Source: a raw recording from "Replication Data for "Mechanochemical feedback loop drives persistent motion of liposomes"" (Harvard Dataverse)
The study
A cell-free system with no living cells. Purified E. coli MinD, an ATPase that binds membranes with ATP, and MinE, which stimulates ATP hydrolysis and MinD release, are combined with cell-sized liposomes on a negatively charged supported lipid bilayer and imaged by confocal microscopy. Recordings in the collection vary buffer salts, lipid phase separation and the position of MinE's tag.

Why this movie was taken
It is one of several recordings with phase-separated liposomes (DOPC/DOPG/DSPC/cholesterol), here with MinE-His, 0 mM MgCl2 and 100 mM KCl. Panels, top to bottom: MinE (green), lipid (red), merge; these identities are inferred. The lipid dye labels the disordered phase, so ordered domains are dark. MinD is present but not shown. The view is from above; plane or projection is unknown, so height cannot be judged. There are 158 frames, 100 s apart, from 0 to 261.7 min (printed clock h:min:s). Scale bar 5 µm; about 0.067 µm per pixel after 3x enlargement. Time of protein addition is unknown, so time zero need not be the start of the reaction. This is the authors' rendered video, probably a crop of a larger field.

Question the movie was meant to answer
How do MinE and phase-separated liposomes on the bilayer behave over time in this buffer, and does either change in distribution, shape or position?

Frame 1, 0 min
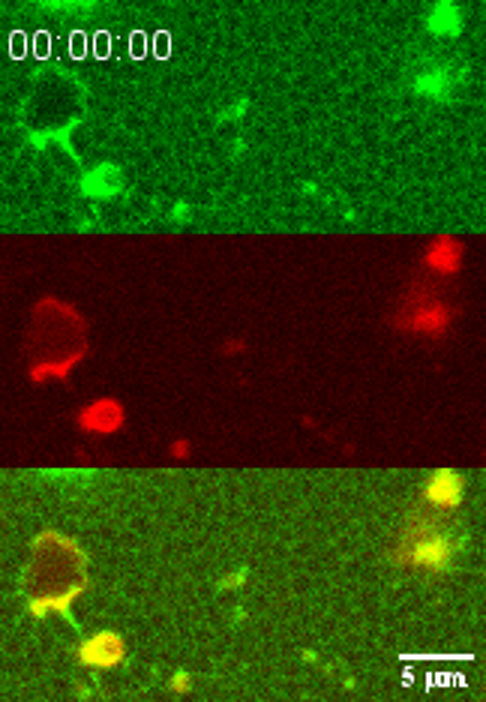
MinD and MinE form an ATP-driven membrane-binding cycle. ATP-bound MinD docks on negatively charged lipid and recruits MinE, which triggers hydrolysis and releases MinD to recharge with ATP. In other reconstitutions this cycle produces travelling or quasi-stationary patterns (PMC6803595). Here the proteins can bind both the supported bilayer and the liposomes resting on it, so the experiment asks whether their activity redistributes MinE, or reshapes or moves liposomes whose membrane has separated into ordered and disordered phases.

MinE is already concentrated on the liposomes. The largest, roughly 4–5 µm across, has a MinE-lined rim and a lumen dimmer than its surroundings, so the protein is apparently acting from outside an intact vesicle. Its membrane is uneven: MinE and lipid dye are both strongest along the side facing a smaller liposome, suggesting that MinE, probably through MinD, favours disordered membrane there, although folded or stacked membrane would look similar. A MinE-rich strand with little dye reaches from this side toward the neighbour; it could be a thin membrane tether or a protein assembly. Smaller liposomes are strongly MinE-positive, and a few MinE spots carry little dye. Elsewhere MinE is nearly uniform, with at most a faint texture about 1.4 µm in spacing, so patterning of the bilayer may just be starting.

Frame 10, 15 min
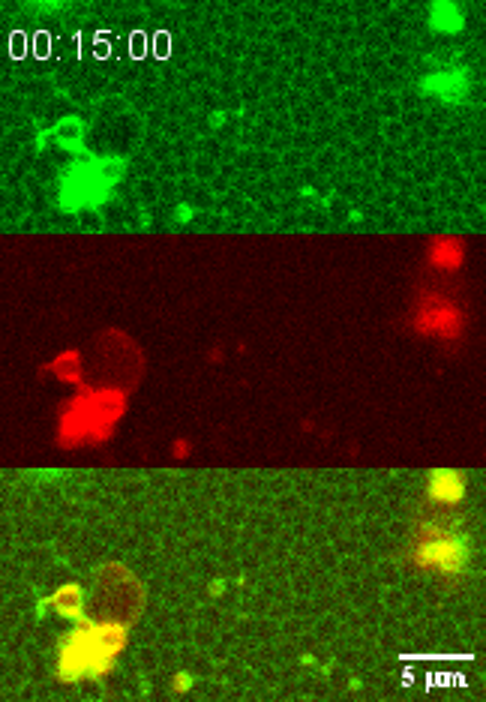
MinE on the supported bilayer is organising itself: a barely detectable texture strengthens over the first 5–10 min into a fine mesh, about 1.4 µm from centre to centre, that covers the field. This fits membrane patterning by the MinD–MinE cycle. Much of the mesh stays in register between frames, like the quasi-stationary patterns of other reconstitutions, in which the proteins nevertheless keep exchanging (PMC6803595).

The liposomes rearrange in two phases. Over the first 7 min the large vesicle's rim becomes incomplete while its lipid-rich side rounds into a small ring. Then, within one 100 s step between 7 and 8 min, a large MinE- and dye-rich membrane mass appears on the neighbour. The neighbour's own ring is still visible inside it, so the extra membrane probably landed from above rather than growing out of it. A pale vesicle of the same size as the original, round again, shifts about 1.6 µm in that step and about 4 µm in all by 15 min, and sits against the mass. Tether pulling or MinDE-driven adhesion could move it, but so could the arriving membrane. A faint MinE strand remains near its former place. The pale vesicle carries little MinE apart from a faint arc; MinE is strongest on the dye-rich membrane.

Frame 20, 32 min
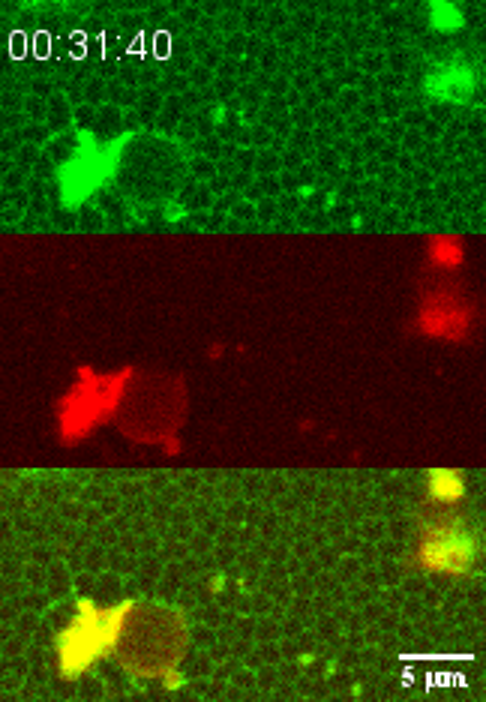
MinE on the supported bilayer has sharpened from a fine mesh into a honeycomb, with linked MinE-rich walls around MinE-poor compartments roughly 1–1.5 µm across, largest beside the membrane mass. The walls gain contrast while their spacing grows only slightly, to about 1.6 µm, so the MinD–MinE cycle is reinforcing a quasi-stationary pattern rather than sending out waves, though fast dynamics between frames would be missed.

The pale vesicle slides about 4 µm around the dye-rich mass without losing contact, while liposomes elsewhere hardly move, so this is not whole-field drift. By 32 min it touches a small liposome. The small ring meanwhile folds into the mass by about 27 min, and a MinE- and dye-rich prong extends along the vesicle's edge. Adhesive membrane spreading or MinDE-driven remodelling could be pivoting the vesicle; passive rolling remains possible.

The faint MinE arc on the pale vesicle now follows more of its outline beyond the prong, so this paler membrane binds some MinE too. Its slightly larger outline could reflect rounding or a changed height.

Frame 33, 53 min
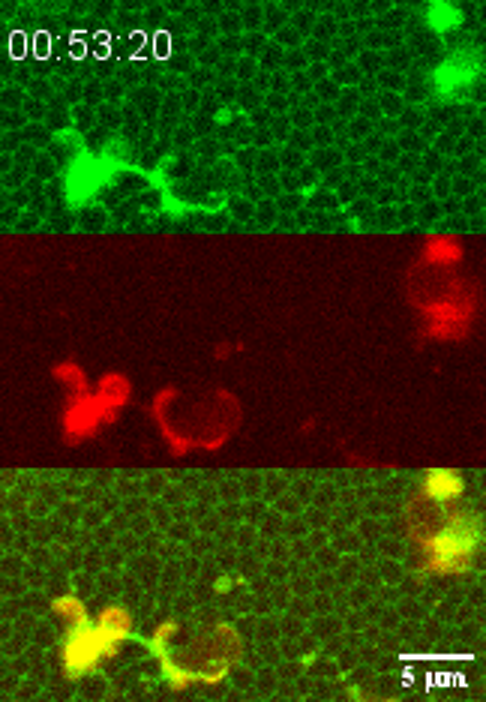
The pale vesicle peels away from the dye-rich mass, their broad contact shrinking to a MinE-rich bridge. The vesicle stays in contact until about 38 min, then moves roughly 3 µm away. At 43 min the bridge contains a dye-bearing prong, but by 50 min it has little dye and abundant MinE, so it probably began as drawn-out membrane that MinE still coats. MinDE activity could be driving the separation, but passive relaxation remains possible.

The vesicle's membrane becomes visibly uneven by 50 min: dye-rich arcs flank a dye-poor gap, as expected for disordered and ordered domains, though lipid arriving from the prong or small liposome, or a height change, could contribute. MinE follows the arc joined to the bridge but is weaker on the far arc, so lipid phase alone does not set its distribution.

The mass sprouts rounded, vesicle-like lobes, with most MinE remaining in its core. A second pale, MinE-poor vesicle becomes clear between the distant liposomes. The honeycomb persists, slightly crisper, supporting a quasi-stationary pattern.

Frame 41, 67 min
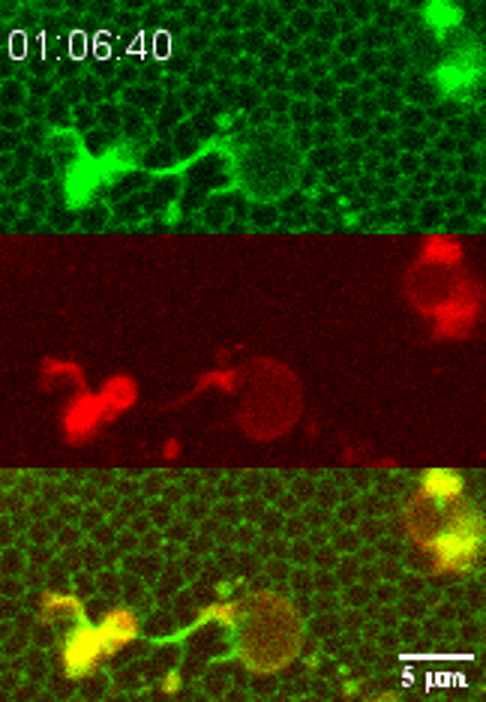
The pale vesicle sheds its dye-rich side as it retreats from the mass. It barely moves until 55 min, then its dye-rich arcs gather into a crescent facing the mass, giving a briefly two-lobed outline at 60 min. By 65–67 min the crescent has narrowed to a funnel and the vesicle is round, about 5 µm from its 53 min position. The funnel tapers into a dye-bearing strand that MinE coats all the way to the mass, strengthening the case for a membrane tether. Disordered membrane is probably being drawn into it; whether MinDE pulls, or the vesicle drifts and the tether stretches, remains open.

A small liposome is left behind on a MinE-rich side strand, so the bridge is now branched. The vesicle's dye signal becomes more even, with faint MinE across it; domain rearrangement or a changed height could explain this.

The honeycomb's compartments lose MinE sharply from about 62 to 67 min, while their spacing stays near 1.7 µm. The same loss occurs at the same time in other areas of this run, so it probably reflects the shared protein pool or the cycle itself rather than the local liposomes.

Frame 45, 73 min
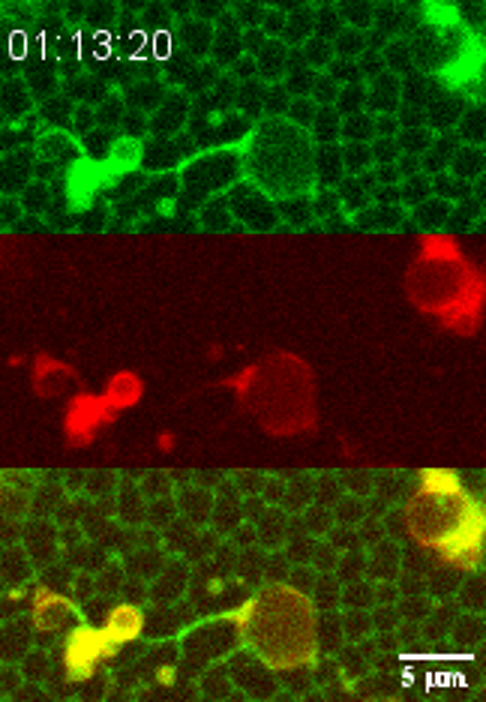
The bilayer pattern coarsens abruptly. Between 67 and 73 min the number of MinE-poor compartments falls by about 40% and their spacing widens from about 1.7 to 2.1 µm as compartments merge and walls re-form in new places. Other areas of this run switch at the same moment, so a shift in the shared proteins or in the cycle's balance is likelier than a local effect of the liposomes.

The pale vesicle slows to about a third of its earlier pace and appears to spread. Its round outline broadens slightly and becomes angular, with corners at the tether funnel and along its far lower edge, where honeycomb walls meet it. Local adhesion or pulling at these contacts probably deforms a slack membrane, although a changed height could also alter the outline. MinE across its middle stays level; it looks brighter mainly because the compartments around it have emptied, though its far rim gains some MinE.

The tether persists, but its dye-bearing funnel shortens while MinE still coats the strand, so disordered lipid may be flowing back. On the mass, one lobe resolves into a small vesicle with a MinE- and dye-rich rim, and the prong opposite borders a faint ring. MinE- and dye-rich membrane begins to bridge the two distant liposomes beside the second pale vesicle.

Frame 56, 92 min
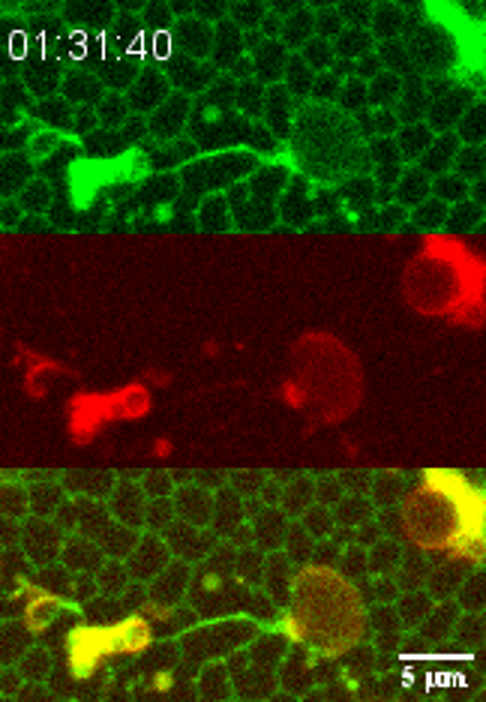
The pale vesicle keeps retreating from the membrane mass. It creeps about 3 µm at a fairly steady pace, slightly under 0.2 µm per minute, while neighbouring liposomes stay put, and the MinE-coated tether lengthens with it without breaking. Dye remains only faint along the strand; the funnel instead flattens against the vesicle, then gathers by 88–92 min into a compact patch at the tether's root. Disordered lipid probably pools there, although a small bud or folded membrane would look similar.

That root is now a MinE-rich junction where several strands and honeycomb walls converge, so the bilayer pattern and tether may be mechanically linked, or merely overlap. The rest of the vesicle loses its angular corners but keeps a partial, fluctuating MinE rim. A MinDE-driven gradient in adhesion could move it, but so could passive drift.

The vesicle beside the prong tightens into a smaller, more MinE-rich ring. The two distant liposomes fuse or pack into one MinE- and dye-rich crescent embracing the second pale vesicle by about 82 min. Honeycomb compartments change little in number while their layout keeps adjusting and their walls sharpen, so the rapid coarsening has ended.

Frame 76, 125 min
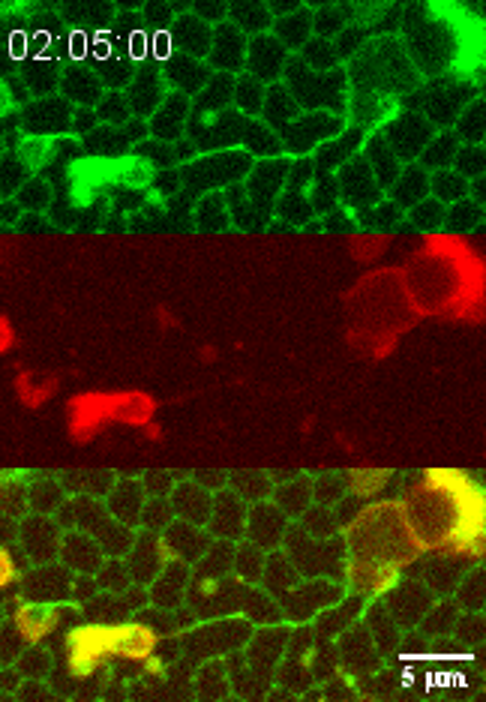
The pale vesicle continues away from the mass, now turning toward the second pale vesicle, and touches it at about 122 min after travelling roughly 6 µm. That neighbour hardly moves, so the two are not simply drifting together. The moving vesicle stays round until about 103 min, then becomes angular, is notched by 117 min, and is finally elongated with a flattened contact. This suggests a slack membrane held at its rear while spreading on its neighbour; adhesion could help pull it, but only once they touch. A third dye-filled liposome with only faint MinE has meanwhile entered at the field's edge and presses close to the contact by 125 min.

MinE and dye gather on the vesicle's trailing lower edge from 103 min, as the compact patch at the root disperses, and end in a rear lobe with a second MinE-rich strand. Disordered membrane is therefore probably being drawn rearward again.

The original strand lengthens, but its older kinks and branches stay fixed and merge with honeycomb walls. That weakens the picture of a free, stretched tether: much of it is probably anchored to the bilayer, or is MinE patterned along the vesicle's wake. Away from that wake, the honeycomb changes little.

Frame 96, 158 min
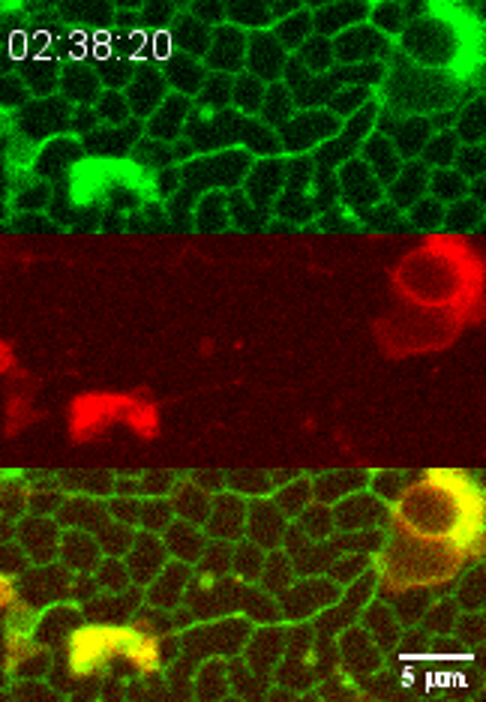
The pale vesicle draws in most of its trailing membrane and settles against the second pale vesicle. Its dye-rich rear lobe shrinks by 130 min and is gone by about 142 min, so the disordered lipid has probably spread back over the vesicle or been left behind, but one corner stays on the MinE-rich knot where the old strands end. The vesicle pivots about 3 µm around its neighbour, overlapping it at 137–142 min before becoming a flattened cap. Adhesion probably now dominates, with the neighbour's brighter rim fitting closely apposed membranes. Honeycomb walls close over the vacated bilayer and the old strands stay in place, supporting the view that they are anchored wake rather than a free tether.

A straight, dye-bearing thread shoots across the bilayer. At 135 min it leads away from where the pale vesicle meets the third liposome; by 137 min it is over 20 µm long. It then becomes broken and kinked, and within about 5 min a MinE-rich wall forms along it where none stood before. A membrane tether that settled onto the bilayer and templated the pattern would explain this, though MinE may simply coat the deposited lipid.

The mass's ring-like lobe and adjoining small liposome blend into an arch, while the small liposome on its far side loosens and dims. Elsewhere the honeycomb remains quasi-stationary.

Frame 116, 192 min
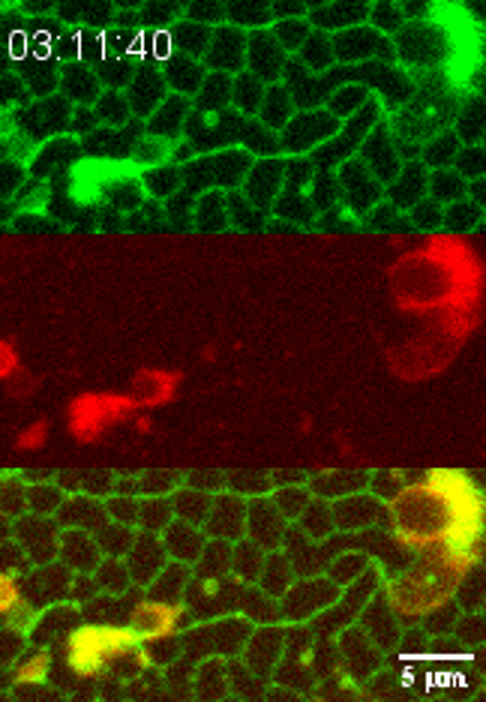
The membrane mass pushes out a small vesicle and loses one leg of its arch. The vesicle is only a faint lobe at 158 min, but by 170 min it is a distinct ring. From about 175 min it shifts outward on a dye-rich neck, and by 187 min its far side is drawn to a point along the old MinE strand. As the arch leg shrinks to a detached remnant, its membrane may feed the ring. MinE coats the ring and neck but stays strongest in the core. The point suggests pulling or adhesion along the MinE-marked track, though slack membrane unfolding would look similar.

The pale vesicle lets go of the wake's end between 180 and 187 min, rounds up and has swung roughly 1.5–2 µm around its neighbour by 192 min, leaving a MinE-rich corner behind. As it frees itself, the membrane near the contact turns dye-poor while the free end stays dye-rich, possibly separated domains, and a MinE spot appears on it.

The loosened small liposome splits: a dim part stays put, while a dye-rich patch moves about 2 µm and condenses into a compact MinE- and dye-rich body. The dye thread fades to a faint trace, yet the MinE wall along its path persists, and the honeycomb remains quasi-stationary.

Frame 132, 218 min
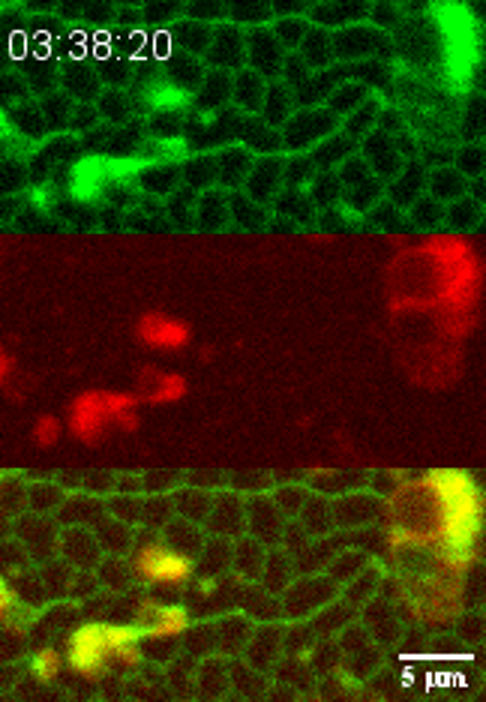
A new liposome lands on the bilayer. At 203 min a diffuse haze of both dye and MinE hangs over the spot, and by 205 min a compact, sharply defined body about 3–4 µm long sits there, a few micrometres from the membrane mass, and then stays in place. The haze fits a body descending from above the focal plane, and its MinE signal means it was already coated before it settled. The mass and its small vesicle look little changed at that moment, which also argues against budding.

The small vesicle on the mass is clearly ring-shaped until 205 min, then flattens while its far tip creeps outward by about half a micrometre. By 218 min its lumen has shrunk and its dye gathers at the end farthest from the mass, fitting partial collapse, domain rearrangement or a changed height.

The pale vesicle stays against its neighbour but swings into line with it and narrows. Its dye-poor zone near the contact rounds up into a distinct patch, as an ordered domain would, while the free end stays brighter; MinE is diffuse across both. Honeycomb walls subdivide some elongated compartments beside the old wake, so the vacated bilayer is still repatterning.

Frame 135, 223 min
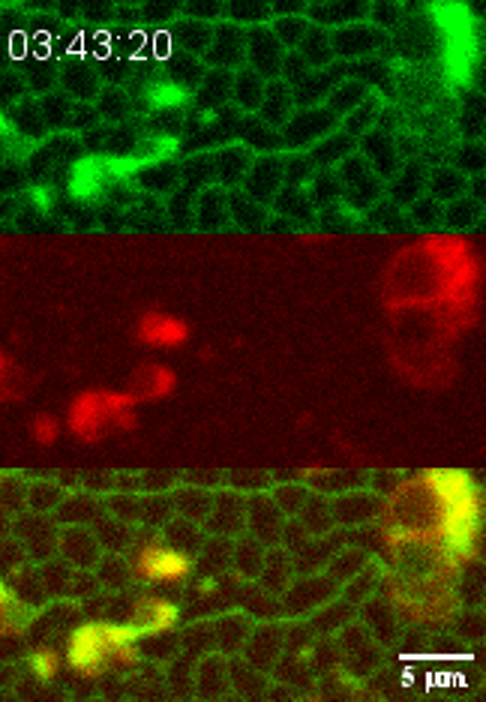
The small vesicle on the membrane mass pulls its dye-rich tip back. The tip retreats about 0.8 µm between 218 and 223 min, while the MinE-rich strand and surrounding honeycomb walls stay put. It had advanced by a similar, slightly smaller distance over the preceding ten minutes, so the membrane is largely undoing a recent extension. Loss of an attachment to the strand would let a loaded tip recoil in this way, but the contact itself is not resolved, and shape fluctuation or a tilt in height would serve as well. The vesicle's lumen is still faintly visible, so it has not fully collapsed.

The pale vesicle's free end looks less filled, with a rounded outline around a dimmer lumen. Disordered lipid may be redistributing over it, but the whole field is slightly out of focus from about 218 to 223 min, as are other areas of this run, so part of this change could be optical. MinE on it remains diffuse.

The newly landed liposome hardly moves, and the honeycomb keeps its main walls, only blurred by the focus shift, consistent with a quasi-stationary pattern.

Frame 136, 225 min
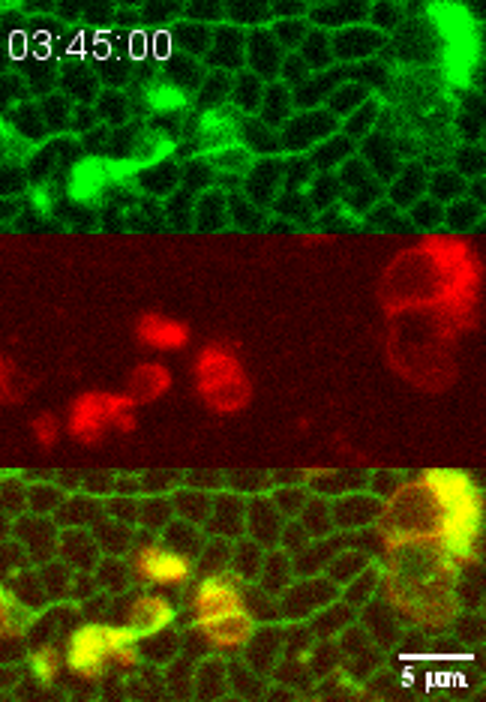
A second liposome joins the bilayer, arriving within a single 100 s interval. At 223 min only a small MinE spot and faint dye specks lie there; by 225 min a dye-rich body about 5 µm long sits across the MinE strand, close to the small vesicle on the mass. The existing liposomes keep their size and number, so it most likely settled from solution, though rapid lateral arrival is possible.

The newcomer has two parts that already differ: a dye-filled end rich in MinE, and a ring-like end with a dimmer lumen and only about half as much MinE for its dye. It may be two adhering vesicles or one folded membrane. MinE either reached it in solution or bound within 100 s, but is still weaker than on the mass. The strand continues beneath or across it.

The small vesicle on the mass draws back slightly further and rounds into a clearer ring. Its membrane therefore had slack to spare and had not collapsed, although returning focus also helps the ring stand out. The honeycomb is otherwise unchanged.

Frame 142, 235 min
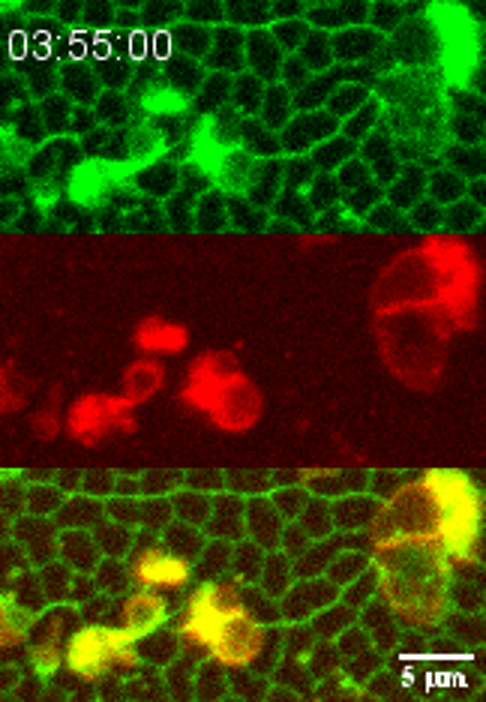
The second newcomer spreads on the bilayer. Between 225 and 228 min its filled end widens and becomes star-shaped, with corners reaching toward the MinE strand and nearby honeycomb walls, then changes little. MinE and dye brighten there together, so more membrane is accumulating or settling onto the surface, and MinE follows it. The other end is a clear ring about 3 µm across that keeps roughly half as much MinE for its dye as the filled end, a difference present since it landed. The two parts must differ in something lasting, such as lipid phase, charge or stacking; they also resemble the older mass and pale vesicle. The corners suggest adhesion: in other work MinDE spreads stacked membranes over a supported bilayer through adhesion (PMC7986748).

The small vesicle on the mass keeps rounding as its MinE-rich edge thins, consistent with continued relaxation. The pale vesicles broaden slightly along a straighter, dye-bright contact, fitting sustained adhesion. The compact body on the mass's far side begins to loosen and dim again. The honeycomb keeps its main walls.

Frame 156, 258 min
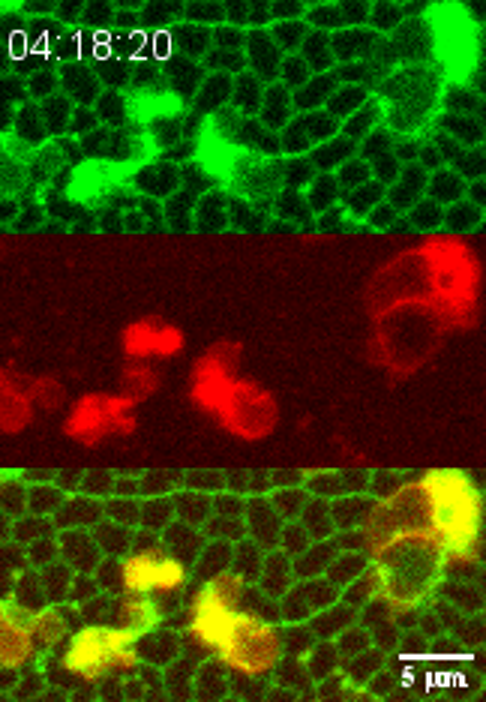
The liposomes keep remodelling over a MinE honeycomb whose main walls hold, so their movements do not require rearrangement of the whole bilayer pattern. The honeycomb itself becomes slightly finer, with perhaps 10–20% more compartments as thin walls divide the larger ones.

The small vesicle on the membrane mass stops rounding: its ring blurs and dims from about 242 min, while the MinE-rich arm beside it bends toward the first newcomer. That compact body holds still until 255 min, then by 258 min extends roughly 1 µm toward the arm as two dye-rich lobes, with MinE nearly bridging the gap. Spreading along this MinE-marked contact could be drawing it in. Partial collapse or a changed height could explain the vesicle's blurring.

The compact body on the mass's far side disperses, and a pale round vesicle with faint MinE occupies the neighbouring MinE-poor arc by about 248 min; its membrane may come from that body.

The pale vesicle shortens into a rounder outline, and its straight contact now bows into its neighbour, which suggests higher tension or pressure than in the neighbour, or a shift in their overlap. MinE lines its rim clearly by 255 min.

The second newcomer's ring-like end moves somewhat under 1 µm outward, yet keeps about half the filled end's MinE for its dye.

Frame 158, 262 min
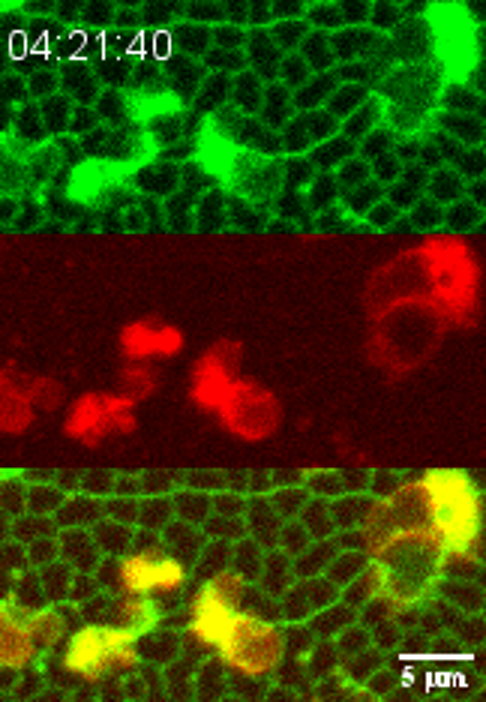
The system barely changes over these last 200 s, so the movie ends with the liposomes in a pause rather than mid-event. The first newcomer keeps its two dye-rich lobes and gains no clear ground toward the mass's MinE-rich arm, so its extension at 258 min has stalled, perhaps because the contact is resisted by membrane tension or adhesion to the bilayer. The second newcomer keeps its MinE-rich, folded-looking end and its rounder end with weaker MinE. The pale vesicle stays pressed into its neighbour; its rim holds its MinE, and MinE over its middle edges up slightly, which could be slow binding or a small shift in height.

The honeycomb and the wake strands also hold their places, with only local flicker. Earlier liposome movements came in bursts separated by pauses, so this stillness need not mean that MinD–MinE cycling has stopped: in comparable quasi-stationary patterns bleaching experiments show constant protein exchange (PMC6803595), which these images cannot reveal.

